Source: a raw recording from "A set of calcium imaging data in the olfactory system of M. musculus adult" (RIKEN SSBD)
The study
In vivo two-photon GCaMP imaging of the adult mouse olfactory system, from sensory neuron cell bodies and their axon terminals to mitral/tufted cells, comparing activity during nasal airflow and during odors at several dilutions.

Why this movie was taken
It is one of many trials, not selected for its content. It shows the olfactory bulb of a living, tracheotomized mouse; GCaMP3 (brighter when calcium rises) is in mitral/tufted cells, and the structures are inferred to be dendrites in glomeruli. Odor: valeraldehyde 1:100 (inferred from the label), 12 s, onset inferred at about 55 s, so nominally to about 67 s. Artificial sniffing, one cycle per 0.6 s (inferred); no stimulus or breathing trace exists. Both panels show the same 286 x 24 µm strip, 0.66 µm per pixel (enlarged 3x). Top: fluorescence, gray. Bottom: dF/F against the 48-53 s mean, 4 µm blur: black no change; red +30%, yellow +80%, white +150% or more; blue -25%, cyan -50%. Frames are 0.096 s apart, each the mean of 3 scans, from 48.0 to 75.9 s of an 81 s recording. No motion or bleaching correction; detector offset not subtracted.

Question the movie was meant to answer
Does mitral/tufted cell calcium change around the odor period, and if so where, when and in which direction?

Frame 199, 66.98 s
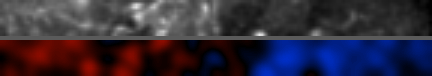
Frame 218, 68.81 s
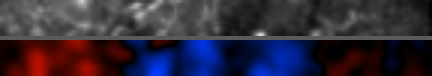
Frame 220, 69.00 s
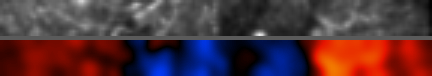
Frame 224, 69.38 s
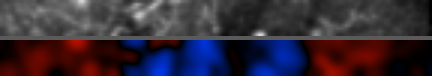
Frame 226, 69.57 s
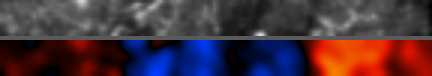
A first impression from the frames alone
Activity switches between the two ends of the strip within about one second of nominal odor offset. The mottled neuropil pulses on every sniff until 66.8 s while the far neuropil is below baseline. The last feeble mottled crest is near 67.4 s and the first far crest at 67.85 s. As the far pulses grow, the inner mottled neuropil sinks to about -10 to -17%. A near-complementary exchange raises the guess that odor-driven glomeruli suppress the far one through short-axon or periglomerular circuits and release it when they stop. The patch is not released, so any such inhibition would have to be selective. Independent receptor responses to falling odor could give the same sequence.

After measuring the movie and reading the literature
Two bulb regions hand over at odor's end
When a strong 12 s odor ended, one region of one mouse's olfactory bulb stopped pulsing with each sniff and, about one sniff later, a neighbouring region that had gone quiet began pulsing strongly, in 4 of 4 trials; whether the first had been holding the second down is untested, and most of the timing speaks against it.

The cause of this switch could not be tested: there is no second dilution, sensory-terminal movie, valve trace or perturbation. What can be said is that the switch is real and repeatable in one field, and that most, not all, of its timing fits independent drive better than inhibition.

SEEN. Mitral and tufted cells carry each glomerulus's output. In 4 of 4 trials of one strip with valeraldehyde 1:100, the inner mottled neuropil pulsed with each 0.6 s sniff until about nominal offset, and the far neuropil, silent and below baseline, began pulsing at the sniff when inner pulses had gone. In this movie the last full inner crest is at 66.89 s and the first far crest at 67.85 s. The patch stays below baseline and the outer mottled part stays raised, so 'mottled neuropil' must be narrowed to its inner part. Image shifts are at most 0.4 px, no frames repeat, and three-scan averaging is short against a sniff. Each region is an average and may contain more than one glomerulus.

AGAINST INHIBITION BY THE MOTTLED REGION (4/4 each). Both regions peak together at onset. Far suppression deepens while inner activity wanes. The far region overshoots, to 32-36% pulse amplitude against 6-8% before odor, and keeps growing for 1.1-2.8 s after inner has settled.

FOR IT, OR UNDECIDED. The traces anticorrelate across the exchange (-0.86 to -0.90), as any common offset would give. Across trials, stronger late inner activity accompanies deeper far suppression (r -0.79, n = 4, not significant). Detrended sniff-to-sniff correlations have both signs, and slow-inhibition fits are indecisive. The positive odor-period correlation largely reflects shared decline and excludes nothing.

INFERRED. Far leads inner at onset by 0.18-0.24 s at half of first peak in 4/4. A more sensitive far glomerulus that is over-driven, goes silent, and is driven again during washout would give the whole sequence from one falling concentration. But far is already sniff-locked before odor in 4/4, so a post-odor enhancement of airflow responses is also possible, and the site, nose or bulb, is open. Published work points both ways (PMC8059884; PMC8474650; PMC11908152).

NEWNESS. Onset-plus-offset glomeruli are in print (PMC8474650). What remains is a sniff-resolved handover between neighbours, 4 of 4 trials, one field; the source paper was not found and may plot it. Decisive tests: lower dilutions should abolish the mid-odor silence if over-drive causes it, and sensory terminals should show the same train if the cause is peripheral.

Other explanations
1. Inner mottled suppresses far and releases it (first reader), about 10% as main cause.
For: 4/4 handovers; exchange-window r -0.86 to -0.90; across-trial r -0.79 (n = 4, not significant).
Against: both regions peak together at onset in 4/4; far suppression deepens while inner wanes in 4/4; overshoot in 4/4; in _20 the inner pulse at the second sniff was undiminished (17 against 14) yet far began at the next sniff.
Not decisive: detrended sniff-to-sniff r -0.23, -0.22, +0.15, +0.54 (n = 10 each); fits with a slow build-up of inhibition (0.3-8 s) gave coefficients of both signs, so slow inhibition is not excluded.

2. Other bulb circuits: unseen glomeruli, local inhibition, rebound or post-odor enhancement of airflow responses, about 20%.
For: PMC8474650 reports on-plus-off outputs not seen in its inputs; far is airflow-locked before odor in 4/4.
Against: sniff-locked overshoot lasts at least 8 s, long for simple rebound (established knowledge).

3. Far pushes inner below baseline: a possible contributor to the undershoot, not exclusive.
For: undershoot develops as far pulses grow, 4/4.
Against: both are high at onset; across trials, larger far response goes with LESS inner undershoot (r +0.62, n = 4, weak). Ordinary after-suppression would look the same.

4. Artefact, about 2%. Shifts at most 0.4 px; no repeated frames; negligible saturation. Averaging 3 scans (0.096 s) is short against a 0.6 s sniff; smoothing and the strip excerpt cannot reverse sign at offset. Region averaging could mix several glomeruli, so 'two glomeruli' is not established.

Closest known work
Nearest: PMC8474650 (opened). Mouse M/T glomeruli under two-photon; 28/500 measurements had on and off responses, 2/500 off only, 9/500 suppressed, not seen in sensory input. Same: onset-plus-offset glomerular output. Differs: repeated odor presentations, no sniff-resolved handover between neighbours. What is left as new: the one-sniff handover itself, 4/4 trials, one field.

PMC11908152 (passages read): M/T glomeruli whose response rises then falls with concentration, linked to high sensitivity. Differs: steady steps; explains it by inhibition, says it is not rapid adaptation.

PMC8059884 (abstract and passages): M/T calcium suppression nearly always matched by suppressed glutamate signal, little evidence for lateral suppression. Differs: no offset exchange in the passages read.

PMC3578271 (passages): off responses in 3% of responding juxtaglomerular cells and 2% of 91 glomerular regions. Differs: other cell type, 2 s pulses.

PMC6397952 (passages): some M/T cells signal concentration decrements within a sniff. Differs: no neighbour exchange in passages read.

PMC4585128 (passages): habituation after 30 s odor attributed to the periphery. Differs: later test pulses.

PMC4672005 (passages): M/T adaptation resembles lowered concentration.

PMC6666444 (Lecoq 2009, peripheral adaptation at high concentration): not open, known here by title and citation only.

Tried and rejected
Positive odor-period correlation as strong evidence against inhibition: downgraded, since shared decline produces it. Fast negative correlation (to -0.36 at 57-66.5 s) as inhibition: mostly the phase lead of far pulses; -0.19 to +0.01 at 60-66.5 s in 4/4. Far start following mottled stop rather than valve: both shift with sniff phase and there is no valve trace, so inseparable. Slow-inhibition model: signs inconsistent, uninformative. Corrections to my first version: correlations now cover all four trials; the late within-sniff lead is 0.08-0.13 s, not 0.15-0.2 s; far pre-odor pulsing is 5.8-7.8% and sniff-locked, not near absent; interpretation softened to 'cannot tell'. A check failed on a library argument and was redone; another trial number was refused.

